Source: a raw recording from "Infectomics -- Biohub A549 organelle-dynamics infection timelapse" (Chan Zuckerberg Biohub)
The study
Live A549 human lung adenocarcinoma cells carrying a fluorescent organelle reporter and a viral-infection biosensor are imaged over time by label-free and light-sheet fluorescence microscopy. With this marker, the collection has six uninfected fields (C1) and six Zika virus fields at MOI 5 (C2).

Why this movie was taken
It is one of the uninfected control fields (no virus or vehicle added), for comparison with infected wells. Top panel: fluorescence, green = G3BP1 (cytosolic; gathers in stress granules), magenta = mCherry infection sensor. From general knowledge, not the record, such sensors are anchored in the endoplasmic reticulum and enter the nucleus once cut by the viral protease. Bottom panel: label-free phase of the same field, one plane. 66 frames, 30 min apart, from 3.5 to 36 h after the other wells were infected; 0.186 µm per pixel. Frame 46 is empty (black). Fluorescence is a projection that may not span the whole cell depth, shown with gamma 0.7 and fixed contrast; the brightest parts can saturate. Bleaching, drift and focus are uncorrected. Fields of one well may overlap. The field was not chosen for any event.

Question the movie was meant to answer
Without virus, how do the cells, the G3BP1 distribution and the sensor signal behave over this period?

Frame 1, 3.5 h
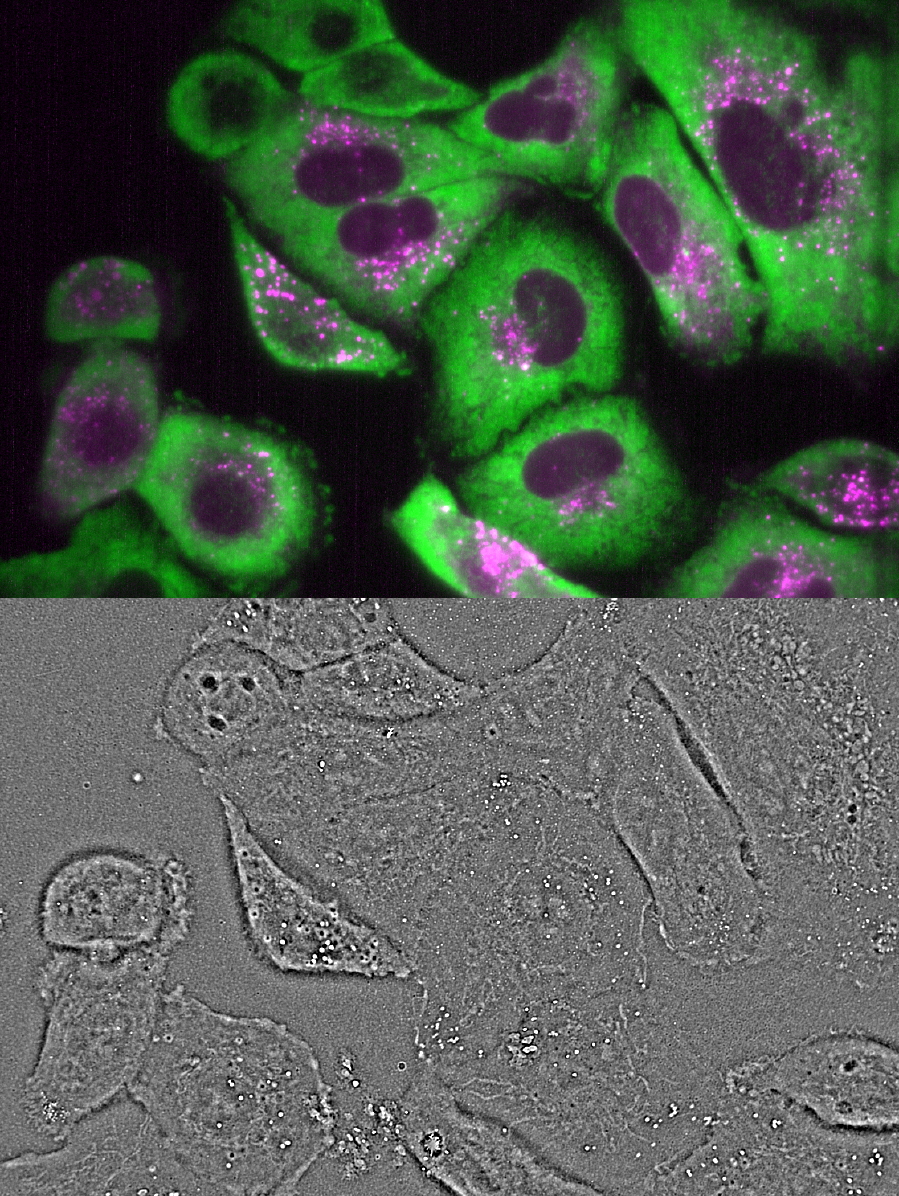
These A549 lung carcinoma cells carry two reporters that answer different questions. G3BP1 is an RNA-binding protein that stays dispersed in the cytosol while mRNAs are being translated. When stress stalls initiation and frees mRNA from ribosomes, G3BP1 condenses with that RNA into stress granules. The mCherry sensor is probably tethered to the ER and released to the nucleus when a viral protease cuts it. With no virus here, the field tests how far growth, crowding and time in culture shift either readout on their own.

At the start the cells look unstressed by the G3BP1 criterion: it fills the cytoplasm smoothly, is excluded from nuclei and forms no obvious granules, though its level varies between cells. Most cells are spread and adherent in loose islands with open space to migrate into; a few are compact or rounded.

The sensor is not a clean ER network. It sits mostly in puncta, often clustered on one side of the nucleus, sometimes in a nuclear indentation. These are probably lysosomes, where mCherry resists degradation, although sensor aggregates are possible. Nuclei also carry a faint mCherry signal already, so without a virus this is baseline (leak, or out-of-focus light), and only a rise above it would suggest cleavage.

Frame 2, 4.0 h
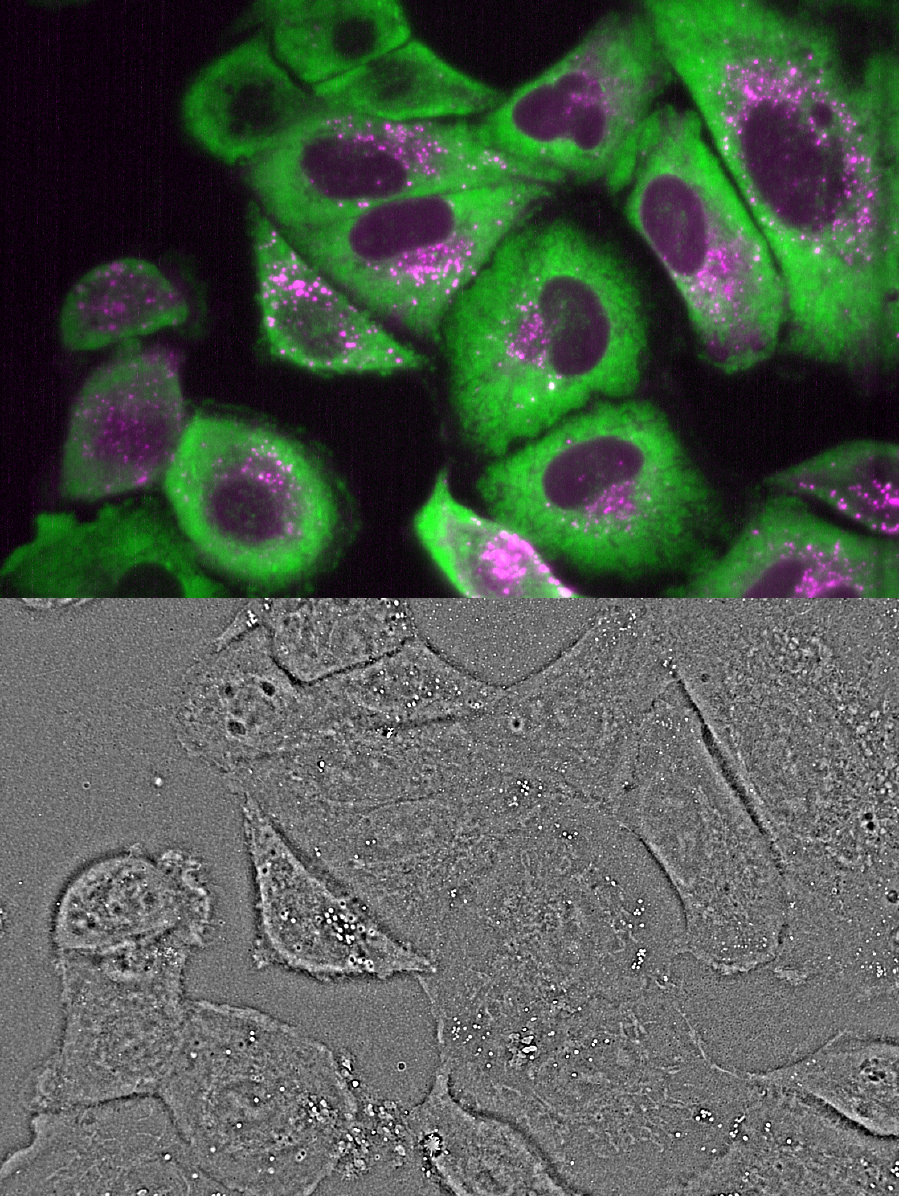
The cells spend this half hour remodelling their shape and internal layout, with no sign of a stress response. The rounded cell at the edge of the upper island flattens against its neighbours: its outline becomes broader and less circular, and its phase border weakens. This fits continued spreading, probably by actin-driven protrusion and new adhesions. Most of the apparent rightward migration is a shift of the whole field, not cell movement.

Nuclei prove easily deformed. One of the paired cells below that island had a two-lobed nucleus, which is now a smooth oval; either cytoskeletal forces constricting it relaxed, or it turned so that the cleft is hidden. In the cell above it, sensor puncta that lined the outer flank of the nucleus have moved round toward one end of it, consistent with vesicles carried along microtubules.

G3BP1 remains diffuse, and nuclear mCherry shows no clear rise, so this remodelling alone triggers neither readout.

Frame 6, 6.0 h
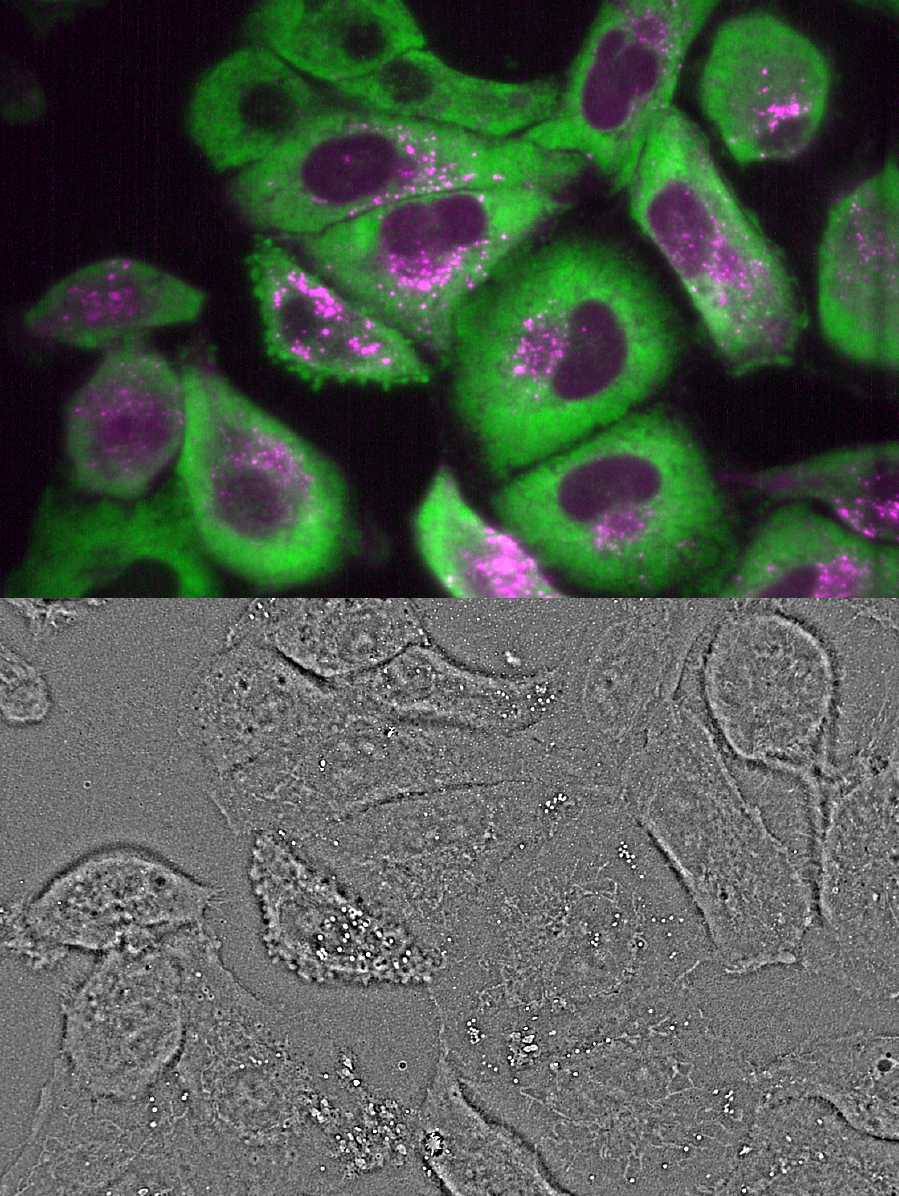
The large, flat cell at the edge of the upper island enters mitosis and appears to have divided by 6.0 h. It is still spread with a clear nucleus at 5.0 h, but by 5.5 h it has rounded up, leaving radial retraction fibres, and G3BP1 fills most of the space its nucleus occupied. This is expected when the nuclear envelope breaks down and the cytosol mixes in. Its sensor puncta scatter at the same time. By 6.0 h two cells lie on either side of its former centre, probably daughters already respreading, though one is cut off by the field edge. G3BP1 forms no granules throughout, so division alone does not trigger that readout.

The triangular cell sprouts many small, G3BP1-containing protrusions, and its sensor puncta look larger. Blebbing from cortical contraction is likely; early injury is possible. One of the paired cells has a two-lobed nucleus again, which supports reversible deformation or rotation.

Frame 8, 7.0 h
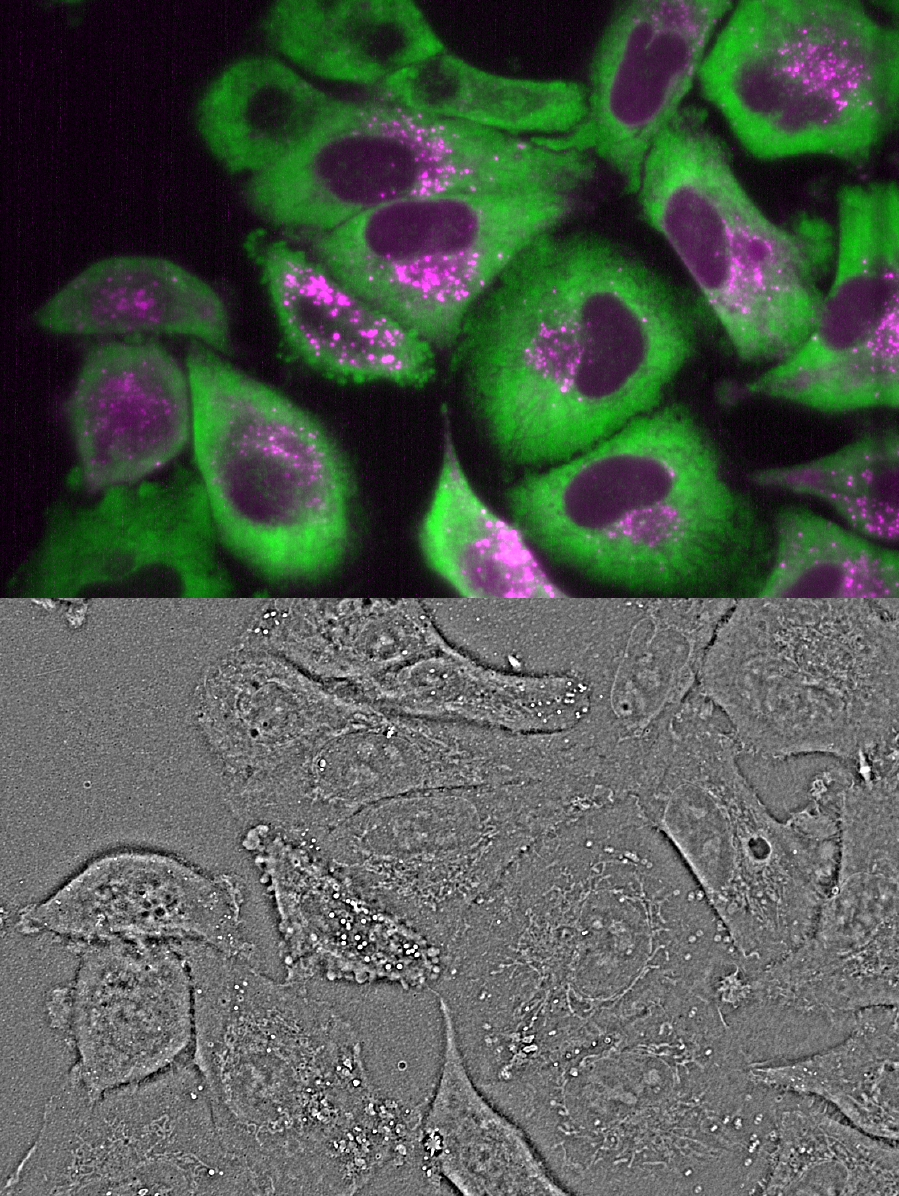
The two cells born at the recent division complete their return to interphase, which strengthens the mitosis reading. By 6.5 h both have flattened and G3BP1 is again excluded from a nucleus, most clearly in the edge daughter. By 7.0 h both are broad and angular, with sensor puncta gathered beside the nucleus. Rebuilt envelopes and microtubule transport toward the centrosome probably explain this. G3BP1 stays smooth and neither nucleus shows unusual mCherry, so mitotic exit leaves both readouts at baseline.

The elongated cell between them loses the ruffled edge seen at its lower end and gains a round compartment beside its nucleus, free of G3BP1, mCherry-tinged and sharp in phase. It may be a macropinosome or a swollen endolysosome.

The triangular cell keeps blebbing but retains G3BP1, so it has not lysed; sustained contractility or stress remains possible. The paired cell's nucleus is smooth again, a further reversible change.

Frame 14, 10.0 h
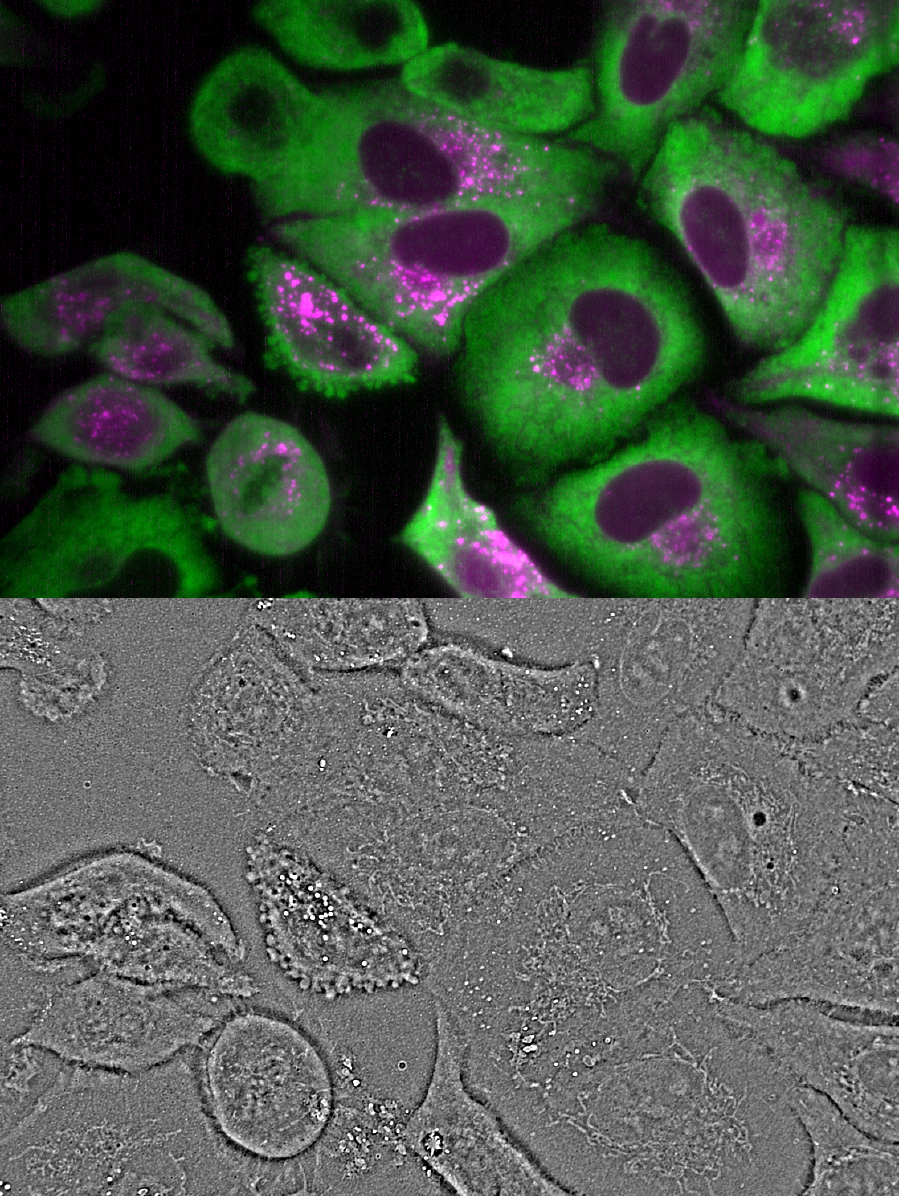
Proliferation continues: one cell of the lower island completes division and its neighbour enters mitosis. The cell beneath the dome-shaped cell rounds up by 8.0 h and is two cells by 8.5 h. By 10.0 h both daughters have flattened, one squeezed against the dome-shaped cell. They differ in apparent size at first, perhaps because they spread at different rates or lie at different heights.

The larger neighbour is still spread at 9.5 h but round at 10.0 h, ringed by retraction fibres. G3BP1 has entered its former nuclear space except for a central band, probably the metaphase plate, where packed chromosomes exclude it. Sensor puncta lie mostly to one side. Neither cell shows G3BP1 granules, so division again leaves that readout negative.

The round compartment in the elongated cell shrinks while that cell broadens toward its neighbour, favouring a macropinosome or endolysosome losing fluid over a permanent vacuole. The triangular cell still blebs yet keeps G3BP1 and adhesion, so its state is sustained, not rapidly lethal. Nuclear mCherry shows no clear rise in the interphase cells.

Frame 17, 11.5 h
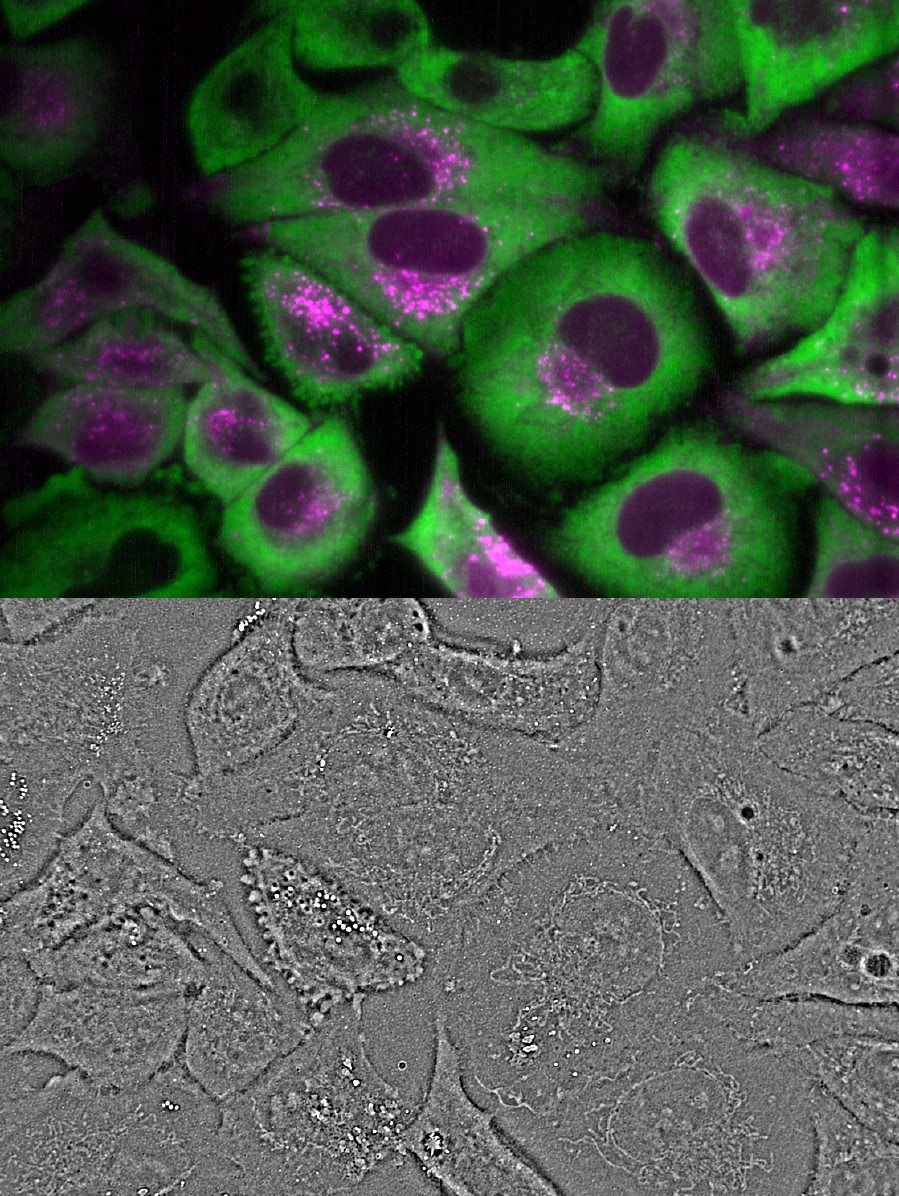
The neighbour that had rounded up completes division, confirming the mitosis reading. By 10.5 h it is two cells lying on opposite sides of the presumed metaphase plate, as expected for a spindle perpendicular to it. Both spread quickly: the larger daughter extends a long protrusion toward the triangular cell, which is gone by 11.0 h, probably a failed attempt at adhesion. By 11.5 h the daughters meet along a straight border and G3BP1 is excluded from their nuclei. Both inherit sensor puncta, and the mCherry over their nuclei is probably overlying puncta rather than cleaved sensor.

The dome-shaped cell flattens and becomes angular, losing its sharp phase border. A weakly G3BP1-positive cell moves into the open space above it. Growth and spreading are therefore filling the gaps.

The triangular cell still blebs along its free edges while its side against the paired cell stays smooth, so contact may suppress blebbing there. G3BP1 forms no clear granules anywhere.

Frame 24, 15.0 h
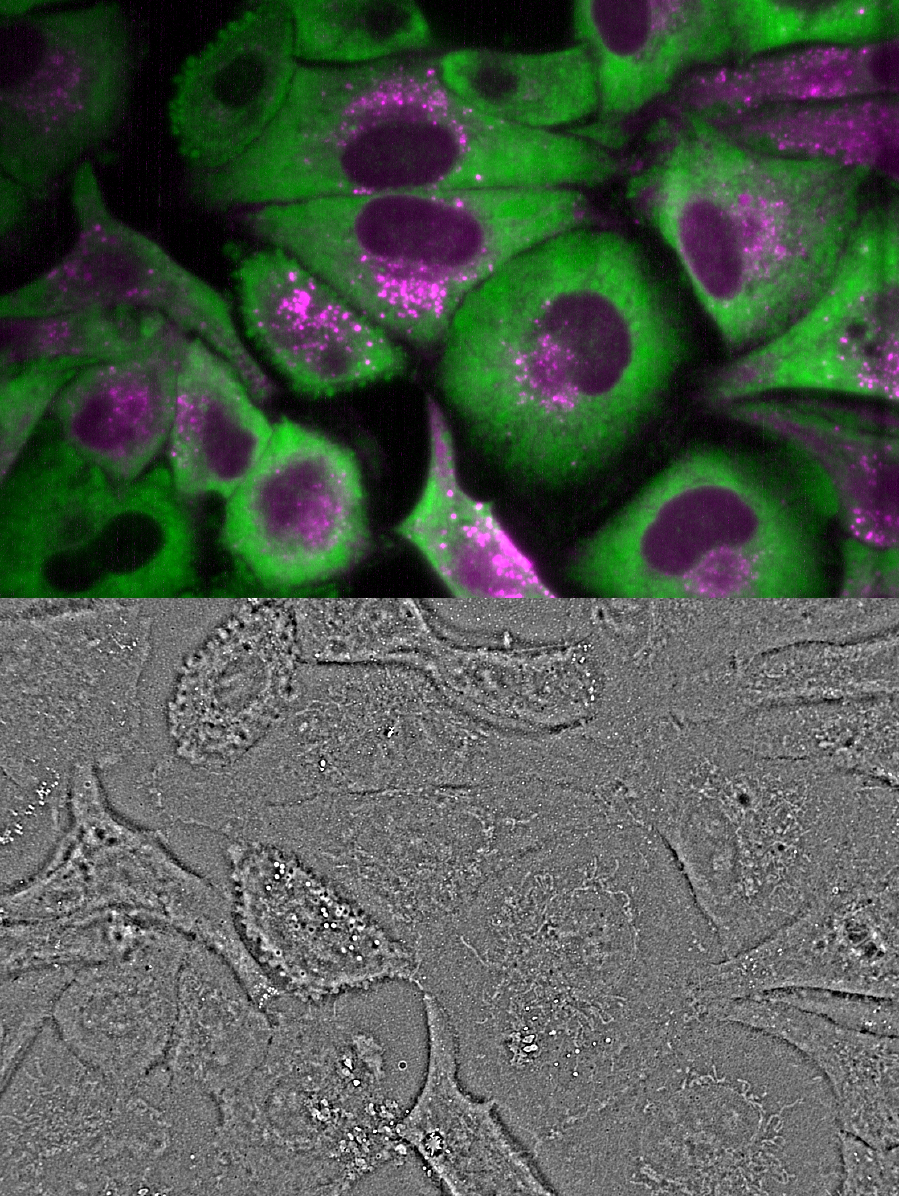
A second cell switches on sustained blebbing, so the triangular cell's behaviour is no longer unique. The cell at the outer edge of the upper island is smooth and angular at 11.5 h, but by 12.0 h it is rounded and fringed with small G3BP1-containing protrusions that persist to 15.0 h. An onset within 30 minutes fits a rise in cortical actomyosin contractility. Imaging stress or early injury remains possible, but the cell keeps its G3BP1 and nuclear exclusion, so it has not lysed. Its blebs are clearest along its free edge, as in the triangular cell.

The paired cells rearrange into mirror images: their nuclei line up across a straighter shared border, and the upper cell's sensor puncta move from beside its nucleus to the side facing away from its partner. In other cells, contacts can hold the nucleus nearby while the centrosome faces away; a similar polarization is plausible here.

In the large round cell, puncta stay in the nuclear indentation, probably anchored around the centrosome. G3BP1 remains diffuse, and there is no convincing sustained rise in nuclear mCherry.

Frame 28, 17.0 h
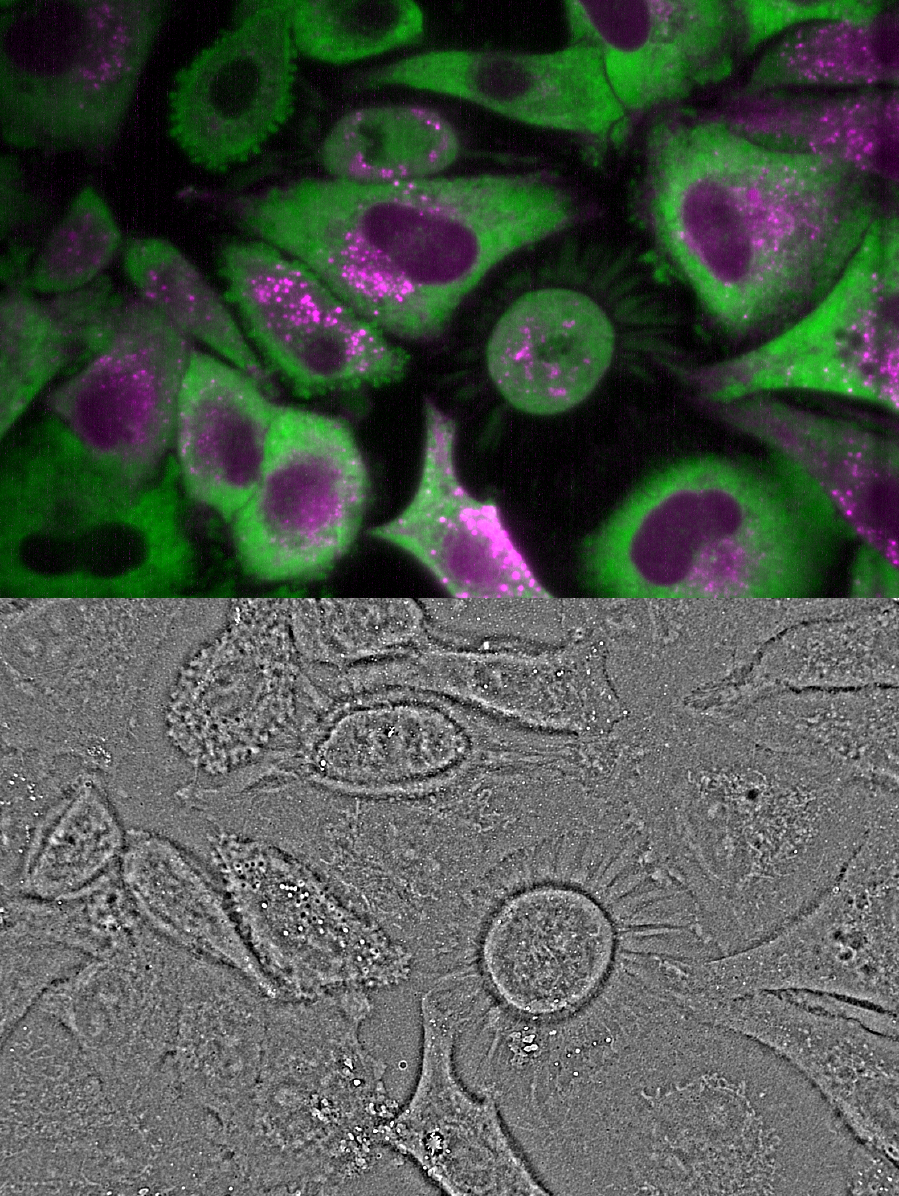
Three cells enter or complete mitosis in this interval, so the population is still cycling. The branched cell beside the triangular cell contracts by 16.0 h and is two round cells by 16.5 h. By 17.0 h the daughters are respreading, one stretched along the triangular cell.

The large round cell and the upper paired cell prepare together. At 16.5 h both are still spread, but their nuclei are rounder and their sensor puncta are redistributing around them, probably as centrosomes separate and microtubules reorganize in prophase. By 17.0 h both have rounded up on retraction fibres, and G3BP1 has mixed into the nuclear space around a darker centre, probably condensed chromosomes. Their weaker G3BP1 need not mean loss, since the projection may miss part of a taller cell. A neighbour elongates into the vacated space.

The triangular cell's blebbing stops at 15.5–16.0 h and resumes by 16.5 h, favouring reversible contractility over progressive injury.

G3BP1 is no longer uniform everywhere. From about 15.5–16.0 h the large, flat cell in the lower open space holds one focus about 1 µm across, inside its sensor cluster where the nucleus is indented. That is where a centrosome would lie. A G3BP1 pool or aggregate held there is plausible; a stress response would be expected to give many dispersed granules instead.

